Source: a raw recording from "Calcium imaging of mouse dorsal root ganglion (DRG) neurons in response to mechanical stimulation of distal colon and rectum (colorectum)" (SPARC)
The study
The authors keep mouse dorsal root ganglia (DRG) connected to the colorectum ex vivo, in 32–34°C Krebs solution, and image sensory neurons during mechanical and chemical stimulation of the gut, to characterize colorectal afferents and locate them across ganglia.

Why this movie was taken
It is one of many recordings collected across ganglia, mice and stimuli, not chosen for its content. It shows the L6 DRG of mouse 20200924 (saline group). The file name indicates graded colorectal distension (15 to 60 mmHg) and "Lyr3"; Lyr1 and Lyr2 files also exist. VGLUT2 neurons express GCaMP6f (brighter when calcium rises); only a small share of a ganglion's neurons serve the colon. Left: widefield fluorescence, reduced in size. Right: the aligned field, showing each spot's rise over baseline relative to its surroundings (black none, white 6%), lightly smoothed in space and time. It hides field-wide changes; movement, focus shifts or debris can light it up, and rings or crescents are probably dust. There are 175 frames, one in 7 of 1225, so brief events can be missed. No time stamps, stimulus onset times or scale are recorded; complete recordings of this series last about 30 to 35 s.

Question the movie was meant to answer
Do any neurons in this ganglion change their calcium signal during colorectal distension, and if so, which, when and for how long?

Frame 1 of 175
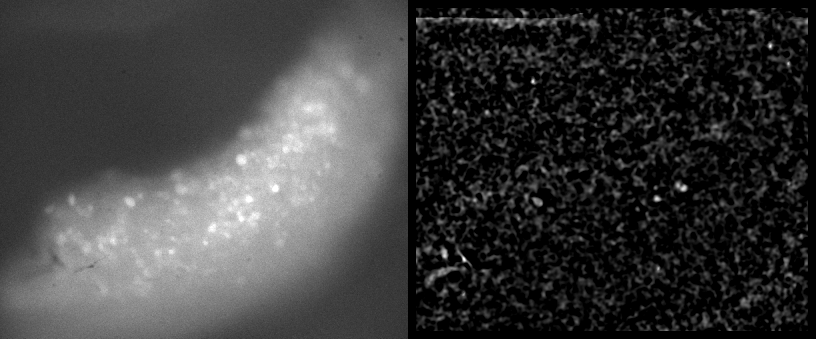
The L6 dorsal root ganglion holds the cell bodies of sensory neurons, each with one axon branch running to the periphery and another to the spinal cord. A few of these neurons supply the colorectum. When distension stretches the gut wall, mechanosensitive endings there depolarize and send spikes toward the cord. Spikes that invade the soma open voltage-gated calcium channels, and GCaMP6f in the VGLUT2 neurons brightens, then fades over roughly a second or so as calcium is cleared. Graded pressure should therefore reveal colonic afferents, their thresholds and whether they adapt.

At this moment the ganglion looks mostly quiet. Many round somata stand out along the curved tissue, but their resting brightness reflects indicator expression, depth and basal calcium, so bright cells are not necessarily firing. In the change map, small rises coincide with a soma in the ganglion's left half and with two bright somata near its middle. These could be ongoing activity or small shifts of bright cells; one frame cannot separate them. The streak and crescent at the left end lie by a dark fibre and the tissue edge, suggesting movement, and the spot above the ganglion lies off the tissue, so neither is neuronal. Whether distension has begun is unknown.

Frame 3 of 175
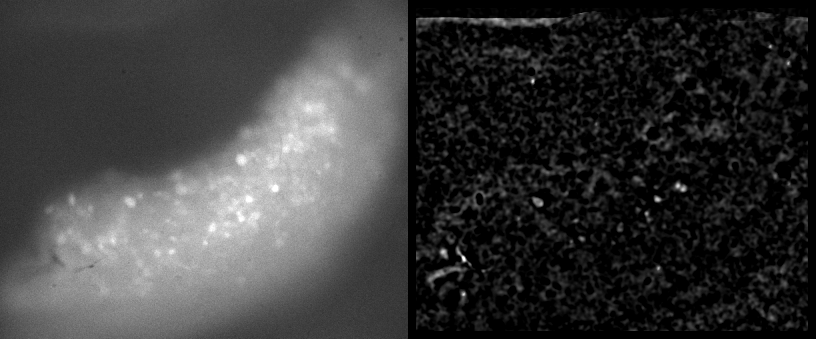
No neuron begins a new calcium response here, so the ganglion gives no sign yet of an afferent volley from the colon. The soma in the left half and the bright somata near the middle hold their small rises almost unchanged. The interval is only about 0.4 s if this recording has the usual length, too short to tell sustained calcium from the slow tail of an earlier GCaMP6f transient.

The left-half soma is the better candidate for real elevation, because its rise fills a compact, cell-shaped area. One of the middle signals is a close doublet at a single bright soma, which a slight shift could produce. Near the left end, another bright soma now appears dark with a faint halo, suggesting a focus change or calcium below its baseline level. The off-tissue spot keeps a dark partner, as a displaced dust speck would, so movement probably still contributes. Distension may not have started, or it may be below threshold for these cells.

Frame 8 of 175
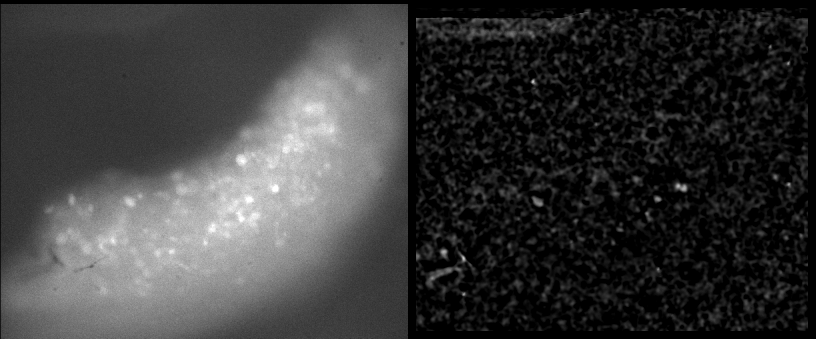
No neuron starts a new calcium response over roughly the next second, so the ganglion gives no sign of an afferent volley while the tissue is still. The compact soma in the left half and the bright somata near the middle stay elevated with little decay. A brief burst that had already ended should have lost much of its GCaMP6f signal by now, so the slow tail of a single transient becomes less likely. These cells could be firing steadily, as some sensory neurons do without a stimulus, but slow bleaching or a small focus offset of bright cells would look similarly flat.

In the last frame the ganglion begins to slide, the first movement of the recording. The dark soma with its halo near the left end fades into the background as the off-tissue speck and the streaks by the fibre weaken. Cells and debris changing together favour a shift in position or focus over a real drop in that neuron's calcium. With the gut still attached, this could be the first pull of filling on the nerve.

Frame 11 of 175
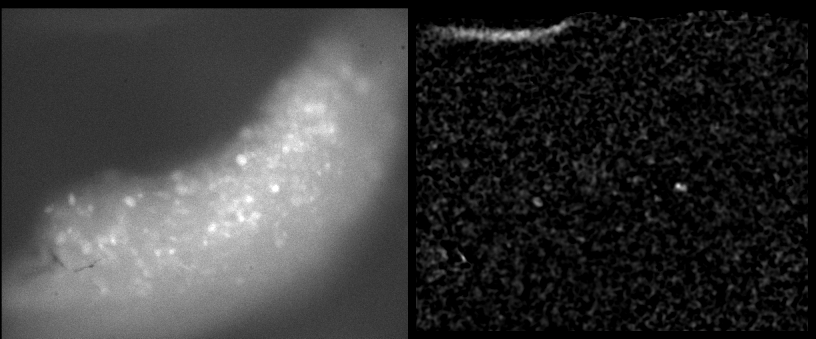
No afferent volley is evident in the ganglion in this roughly half-second, although the gut has probably just begun to fill. What changes clearly is the tissue's position: the slide that has just begun runs on and settles at a new level. In a companion recording from another plane of this ganglion the same slide comes at the same frame, which an unprogrammed bath or muscle movement would be unlikely to match. In earlier work with this preparation, computer-controlled valves raised the pressure in four 5 s steps [PMC6513768]. The slide is therefore probably the first pressure step tugging on the attached nerve, although pressure itself is not recorded.

A band off the ganglion lights up where a faint out-of-focus structure lies, which is movement rather than neurons. The soma in the left half dims, and the smaller of the two middle signals almost disappears, while the close doublet persists. Calcium could be falling in those two cells, but they fade as the preparation shifts and the debris signals weaken. That weakens my earlier preference for the left-half soma as a truly active neuron.

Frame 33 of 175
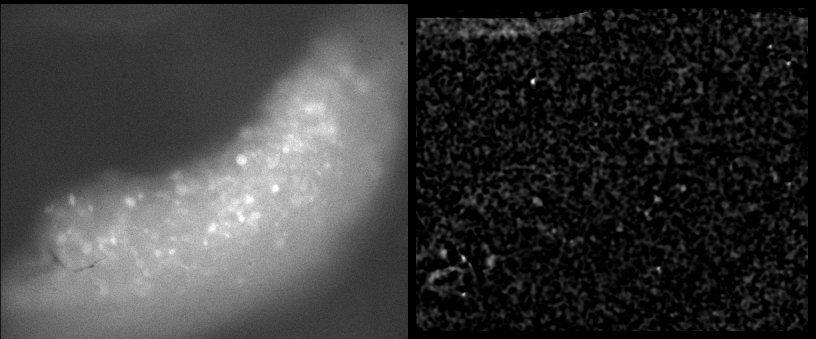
One neuron, a small dim soma beside the dark fibre near the left end, starts firing in these roughly four seconds. While the tissue is steady it brightens about 2 s after the first slide, again about a second later and most strongly about a second after that. The rises of a few percent begin within one or two frames and decay over about half a second, as GCaMP6f does after a spike or short burst. In other recordings of colorectal DRG neurons such transients followed individual spikes up to about 4 Hz [PMC6513768]. A colonic afferent held under a low, maintained pressure could fire this way; spontaneous firing is the alternative.

The close doublet near the middle fades slowly, through falling calcium, bleaching or drift. At the end the ganglion slides most of the way back, about 4.5 s after the first slide, as expected if a 5 s step has ended. The edge band weakens, and the left-half soma brightens together with the off-tissue speck, so its signal probably follows position. Patches and a crescent strengthen around the dark fibre and tissue edge, which is movement, unlike the compact rises of the soma, which came before it.

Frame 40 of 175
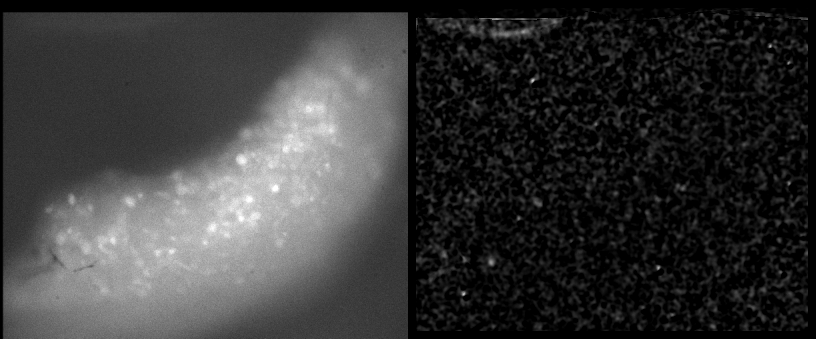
The neuron beside the dark fibre stays active, while no second colonic afferent declares itself over this roughly 1.3 s. Its small rise wavers but does not return to rest, and it remains as a compact, round spot when the patches around it vanish. Its earlier transients came in still tissue, so calcium explains it better than the fibre uncovering brighter tissue, although movement adds to the signal here.

The left-half soma keeps its small rise nearly level, then dims within the last one or two frames, just as the whole ganglion slides. The bright somata near the middle, the crescent and the patches fade at the same moment, and the dark soma with its halo near the left end disappears. Separate neurons would have little reason to lose calcium in step with debris, so a change of position or focus explains these best.

This slide is larger than the first, and within a frame or two of it companion recordings of this ganglion and of another mouse's L6 ganglion slide too. It is therefore probably a second, higher pressure step pulling on the nerve, though pressure itself is not recorded.

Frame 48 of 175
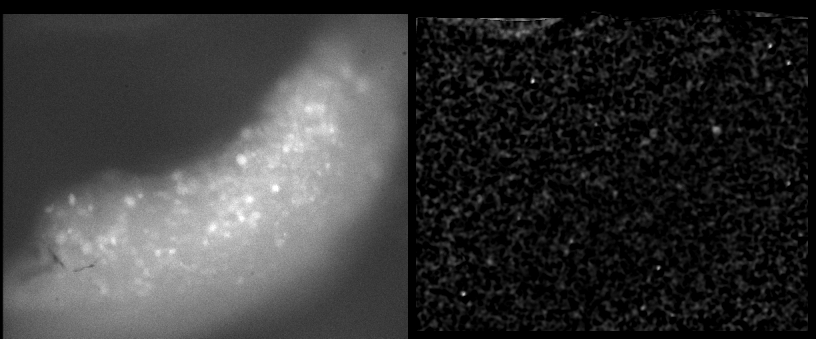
Two neurons are active after the second slide. The soma beside the dark fibre gives another discrete transient: it brightens abruptly about 0.8 s after the slide and fades over about half a second, with the tissue still. Such a rise, without any movement of the fibre next to it, fits a spike or short burst better than the fibre uncovering brighter tissue.

A second soma, in the upper arm, begins to take up calcium roughly a second after the slide and strengthens to the end of the interval. It starts too late to be part of the slide, and there is no surge in debris signals, so calcium is the better reading. A slowly recruited distension afferent or spontaneous firing would both fit.

A fainter rise nearer the concave edge does not share that onset. It builds from the slide itself and then stays level, as a cell brought into a new position or focus would, so it is a poor candidate for a common response. The former left-half and middle candidates stay near baseline.

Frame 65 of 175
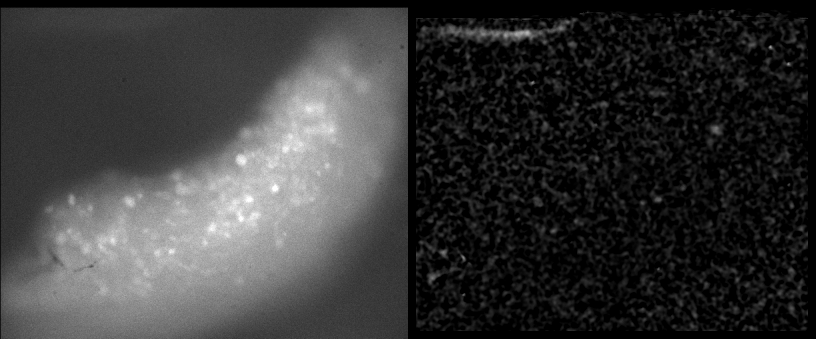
Two neurons keep firing through most of these roughly three seconds. The soma beside the dark fibre gives two more sharp transients, about a second apart, each rising by a few percent within a frame or two and decaying in roughly half a second to a second. In the upper arm, the other soma holds a broader rise with two humps, peaking about two-thirds of the way through, so it is probably firing repeatedly. A third soma farther up the arm strengthens late, which could be later recruitment.

The upper-arm soma begins to dim before the ganglion slides back at the end, and in the fluorescence itself it makes no abrupt step with the slide, so its decline looks like calcium being cleared. The soma farther up the arm also weakens just before the slide, but loses most of its signal with it, so movement cannot be separated. The fainter cell near the concave edge holds level until the slide and then goes out with it, which marks it as positional. The slide comes about 4.5 s after the previous one, so it is probably the end of a second 5 s pressure step.

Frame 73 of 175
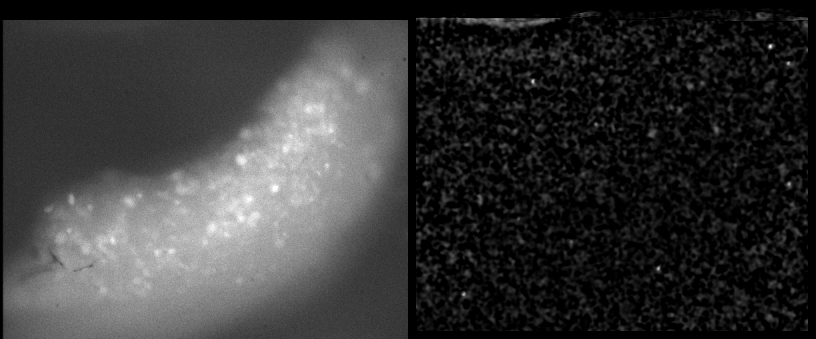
The upper-arm neuron finishes losing its calcium signal over about a second, and no other neuron takes over with a sustained response. Its decline began before the last slide and continues smoothly through it into steady tissue, as expected when firing slows and calcium is cleared. Slow drift of this bright region could add to it, since several debris points sharpen meanwhile. The neuron beside the dark fibre gives one more short rise just after the slide, then falls quiet; with movement so close, that rise is less secure than its earlier ones.

The left-half soma regains a weak rise alongside the patches by the dark fibre, then fades with them toward the end, which again ties its signal to position. The bright middle somata show only a brief, weak rise.

The whole ganglion then slides abruptly and further than before, probably as a third and higher pressure step begins. Faint marks in the upper arm and near the concave edge appear with that slide. Similar marks near the concave edge came and went with the previous displacement, so they do not show recruitment.

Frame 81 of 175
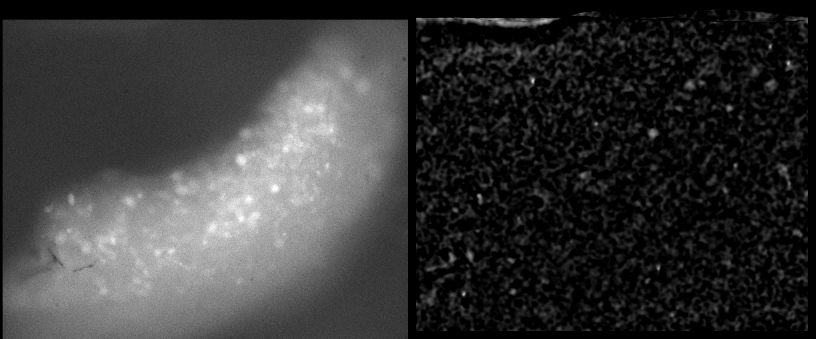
The ganglion has moved to its largest displacement so far, and no neuron gives a secure calcium response in the next 1.5 s or so. One soma near the concave edge and a second farther up the arm brighten with the slide and then hold almost level. Slowly adapting afferents could do that, but the same two cells brightened when the previous displacement began and lost their signal when it ended, and they are brighter now that the displacement is larger. Position or focus therefore explains them better than spiking.

Another small upper-arm soma brightens a few frames later and has mostly faded by the end, as a short burst might, but it is close to the noise. Patches by the dark fibre return and persist, the off-tissue speck keeps its dark partner, and a bright soma in the left half turns into a crescent, all as displacement would produce.

The earlier upper-arm neuron shows only a weak rise that fades, and the neuron beside the dark fibre is quiet. If pressure has stepped up, neither visibly increases its firing, unlike many distension-sensitive afferents, though a loss of focus could hide small transients.

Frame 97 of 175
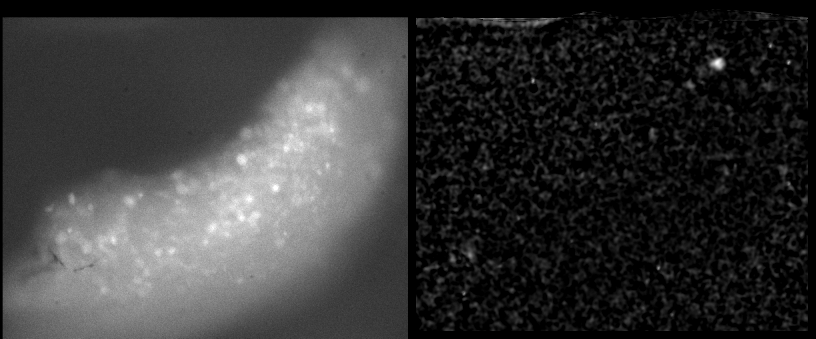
One neuron far up the upper arm, close to the concave margin, now gives the largest calcium response so far. It starts about 2 s after the slide, with the tissue steady, as a faint smudge that sags midway. It then climbs over roughly the last 1.5 s to a bright, compact rise of about 5%. Such a staged climb suggests repeated spikes invading the soma, each adding calcium faster than it is cleared.

The strongest support comes at the end, when the ganglion starts to slide back: the two somata near the concave margin and the patches by the dark fibre dim, while this cell stays bright. Those two somata had held level throughout and fade with the slide, which confirms that they were mainly positional.

The late start, well after the presumed third pressure step, would be unusual for a neuron that simply reports pressure. In a companion recording from another plane of this ganglion, the same cell flares repeatedly, including before any slide. It can therefore fire without distension, and spontaneous bursting is at least as likely as a colonic response.

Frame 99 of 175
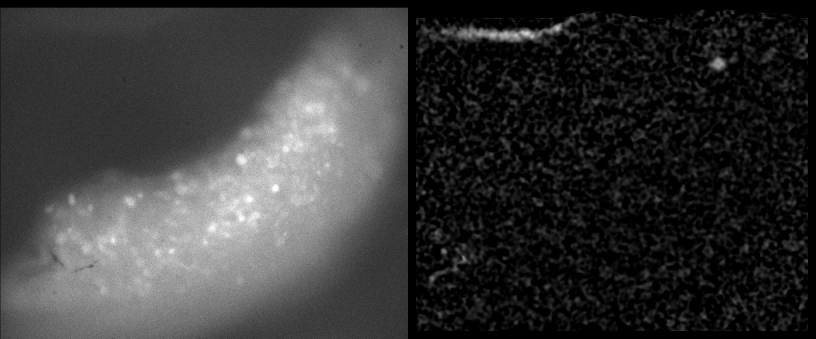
The neuron far up the upper arm keeps its calcium signal through another slide of the ganglion, which strengthens the case that it is truly active. Its compact rise is almost undiminished at first and then dims moderately by the end of this roughly 0.4 s, without changing shape or breaking into a crescent. Meanwhile the debris points fade, the off-tissue edge band surges and streaks return around the dark fibre. A signal made only by displacement should have changed along with them.

The late dimming could be the first part of calcium clearance as firing slows, since pumps and exchangers can lower calcium enough for GCaMP6f to lose part of its signal in this time. The slide could also have taken some brightness from a cell so near the margin. A smooth further decline in steady tissue would favour clearance. No second soma joins it, so any afferent recruitment visible here is limited to one cell, and its link to distension remains unproven.

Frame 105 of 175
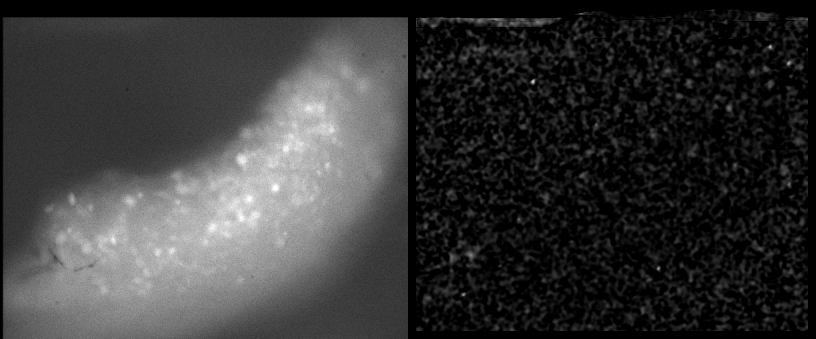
The neuron far up the upper arm appears to be clearing its calcium, completing the largest response so far. Its compact rise shrinks stepwise, is faint after about 0.4 s and merges into the background by about 0.6 s. Meanwhile the edge band and the streaks by the dark fibre stay nearly constant, so the tissue is steady while this one cell fades. That meets the test I set and favours the end of firing over displacement, though a local focus change in this blurred region remains possible. Pumps and exchangers are probably removing calcium faster than any remaining spikes admit it, at a pace that suits GCaMP6f.

The fade follows closely on the return slide, which probably marks the release of pressure, so a colonic afferent that stops firing would fit. The firing began long after the presumed pressure rise, however, so spontaneous bursting would look the same. The ganglion slides again only afterwards, when the edge band weakens and debris points sharpen, so that movement cannot explain the decay. No other soma responds clearly.

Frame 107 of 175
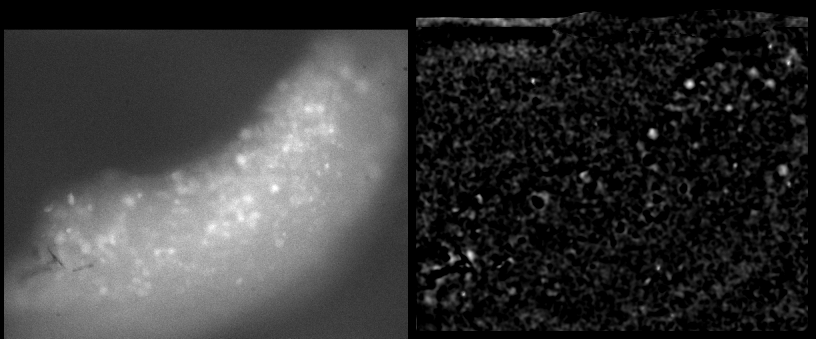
Several somata along the upper arm and its concave margin brighten together within about 0.2 s, most simply because the ganglion makes its largest slide, probably at a fourth and highest pressure step. About five compact, cell-sized rises appear in one step. The two nearest the concave margin are the cells that rose and fell with the earlier displacements, and they are brighter now that the displacement is larger. Bright somata nearer the middle become dark-centred rings, as cells do when they blur, and the patches by the dark fibre surge, so the tissue has probably tilted into a new focus. A volley set off by the pressure step could hide beneath this, but nothing here requires it.

One smaller change has a different shape. The far upper-arm neuron that had just cleared its calcium brightens again by about 3% at the slide and already starts to drop in the next frame, while its neighbours hold. A short burst at the pressure change would fit, though the cell lies so near the tissue edge that the slide itself could flash it.

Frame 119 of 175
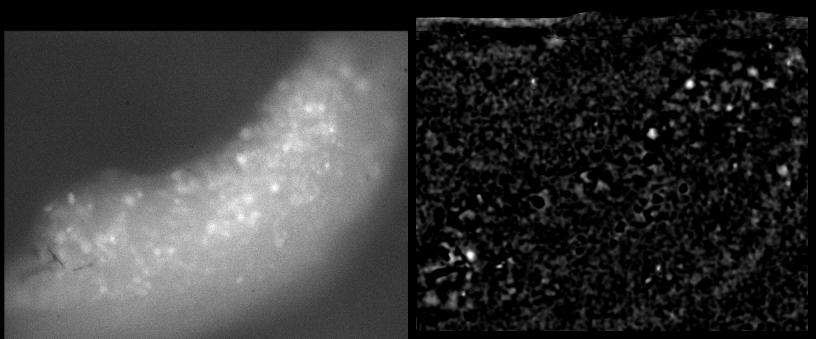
The group of somata along the upper arm and concave margin stays elevated for roughly two seconds, without the separate rises and decays that would mark individual calcium responses. Slowly adapting afferents firing through a held pressure step could keep GCaMP6f up this long. The dark-centred rings at bright middle somata persist too, however, with more of them at the end, and the patches by the dark fibre remain, so the tissue has probably settled into a new position or focus after the large slide.

The soma partway along the concave margin weakens and briefly looks split, then recovers within about a second, while a smaller upper-arm neighbour brightens and dims again. Opposite changes could be separate firing, but the recovery comes with another small slide, and a splitting soma suggests displacement.

The far upper-arm neuron loses its small rise within about a second and stays quiet, and the neuron beside the dark fibre shows only a weak rise at the start that fades as quickly. If this is the highest pressure step, neither fires through it as a slowly adapting, pressure-coding afferent would, unless the change of focus hides them.

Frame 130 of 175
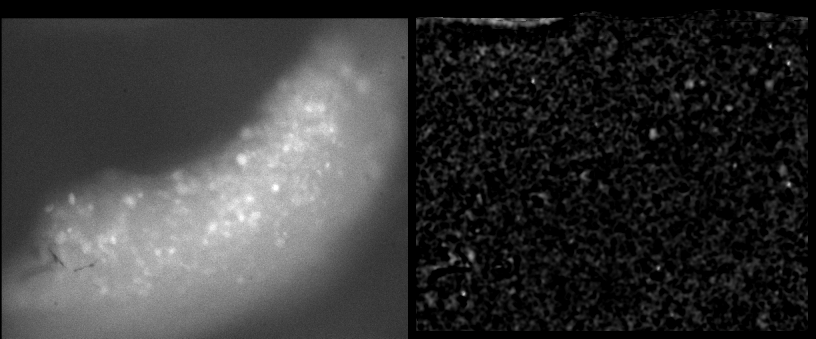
The group response along the upper arm and concave margin collapses when the ganglion moves back, so it was mostly a change of position or focus, not an afferent volley. For nearly two seconds these somata hold almost level, with only slight flicker. Then the tissue slides abruptly and all of them drop to faint remnants, while the dark-centred rings at the middle somata and most of the patches by the dark fibre fade in the same step. Neurons that stop firing would normally clear calcium at their own pace, and non-neuronal patches would not follow. A little real calcium under the shift cannot be excluded.

The displacement lasted about 4.5 s, like each of the three before it. Four equal holds of growing size match a programme of four 5 s pressure steps, as used in this preparation before [PMC6513768], so this is probably the end of the last step.

One neuron behaves differently. The small soma beside the dark fibre brightens by about 2% a few frames before the slide, while the tissue is still and the group stays level. It is weak, but compact and at the place where discrete transients were seen earlier, so a short burst is likely.

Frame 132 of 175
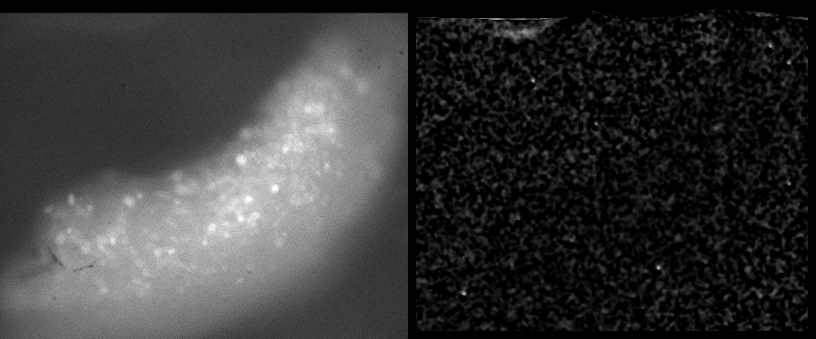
No neuron shows a calcium rise at the end of this roughly 0.4 s, so the ganglion gives no sign of afferent firing now. The last remnants along the upper arm and concave margin mostly vanish in the first step, with at best a trace of the concave-margin soma left, and that is gone by the second. The patches by the dark fibre and the partial rings at the middle somata disappear with them. Cells and non-neuronal structures losing signal together again favours movement, with temporal smoothing stretching the end. It leaves little room for the real calcium I had allowed beneath the shift, although a weak, fast-clearing component cannot be excluded.

The ganglion is still creeping back, as the off-tissue edge band spreads inward, yet no soma lights up. It has lost somewhat more than half of its largest displacement and lies about where the second hold kept it, not back at its starting position. That slow tail suits pressure being released while the stretched tissue recoils gradually, though the pressure itself is not recorded.

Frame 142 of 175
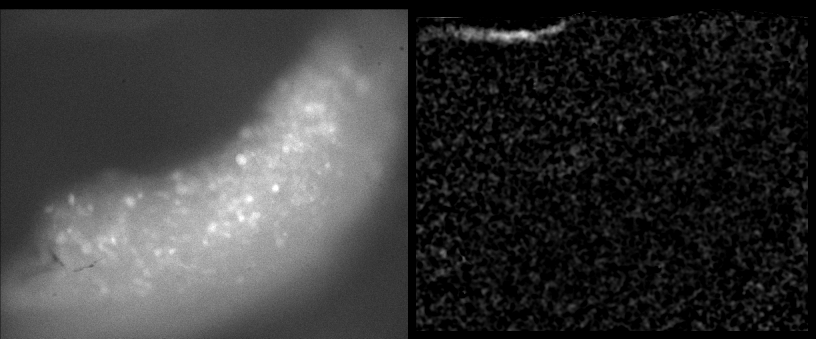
No neuron in the ganglion clearly raises its calcium during these roughly two seconds, and this silence is more informative than most earlier stretches. The bright middle somata show no rings, the patches by the dark fibre stay absent, and the debris points fade until almost none remain. The ganglion creeps back only slowly, toward the position it held in the first, smallest displacement, where the cells lie near their usual focus and a compact rise of a few percent should stand out. The off-tissue edge band strengthens steadily rather than in a jump, which fits that slow creep.

The left-half soma, the middle somata, the upper-arm neurons and the neuron beside the dark fibre all stay close to background. None is firing enough to hold GCaMP6f visibly up, which argues against continuous activity in these cells. After the return slide the gut is probably no longer distended, and afferents that only fire under stretch should then be silent. Sparse spikes producing very small transients could still go undetected.

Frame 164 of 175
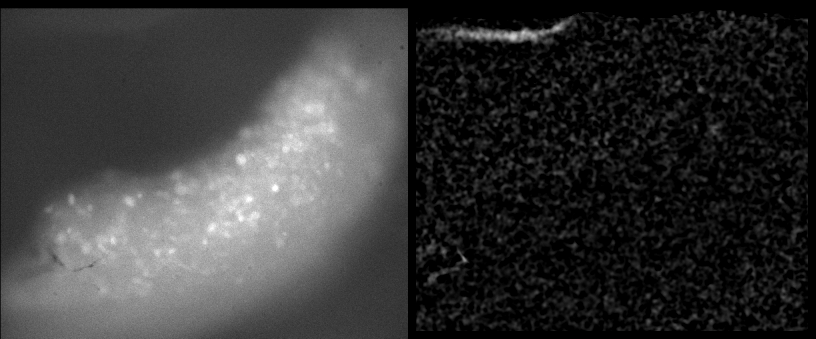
The upper-arm neuron that fired during the second displacement probably fires again here, in the quietest tissue state so far. A broad, weak rise appears at the same place within the first half-second, wavers, climbs to a peak of about 2% roughly two-thirds to four-fifths of the way through, and is only partly gone by the end. It lasts some three to four seconds. The slow climb suggests several spikes or low-rate firing invading the soma before calcium is cleared, rather than one brief burst.

The ganglion does not slide during this time, the off-tissue edge band stays fairly steady and no other soma rises clearly, which favours local calcium. The streaks by the dark fibre slowly return, so mild drift continues, but they keep strengthening while the soma fades. A second rise at the same soma makes the first one more credible as calcium.

It also weakens the link with distension. The last displacement ended about 3 s before this rise began, and the cell gave no comparable rise during the two largest displacements. Slow spontaneous firing therefore explains it better than a pressure response, although gut contractions cannot be excluded.

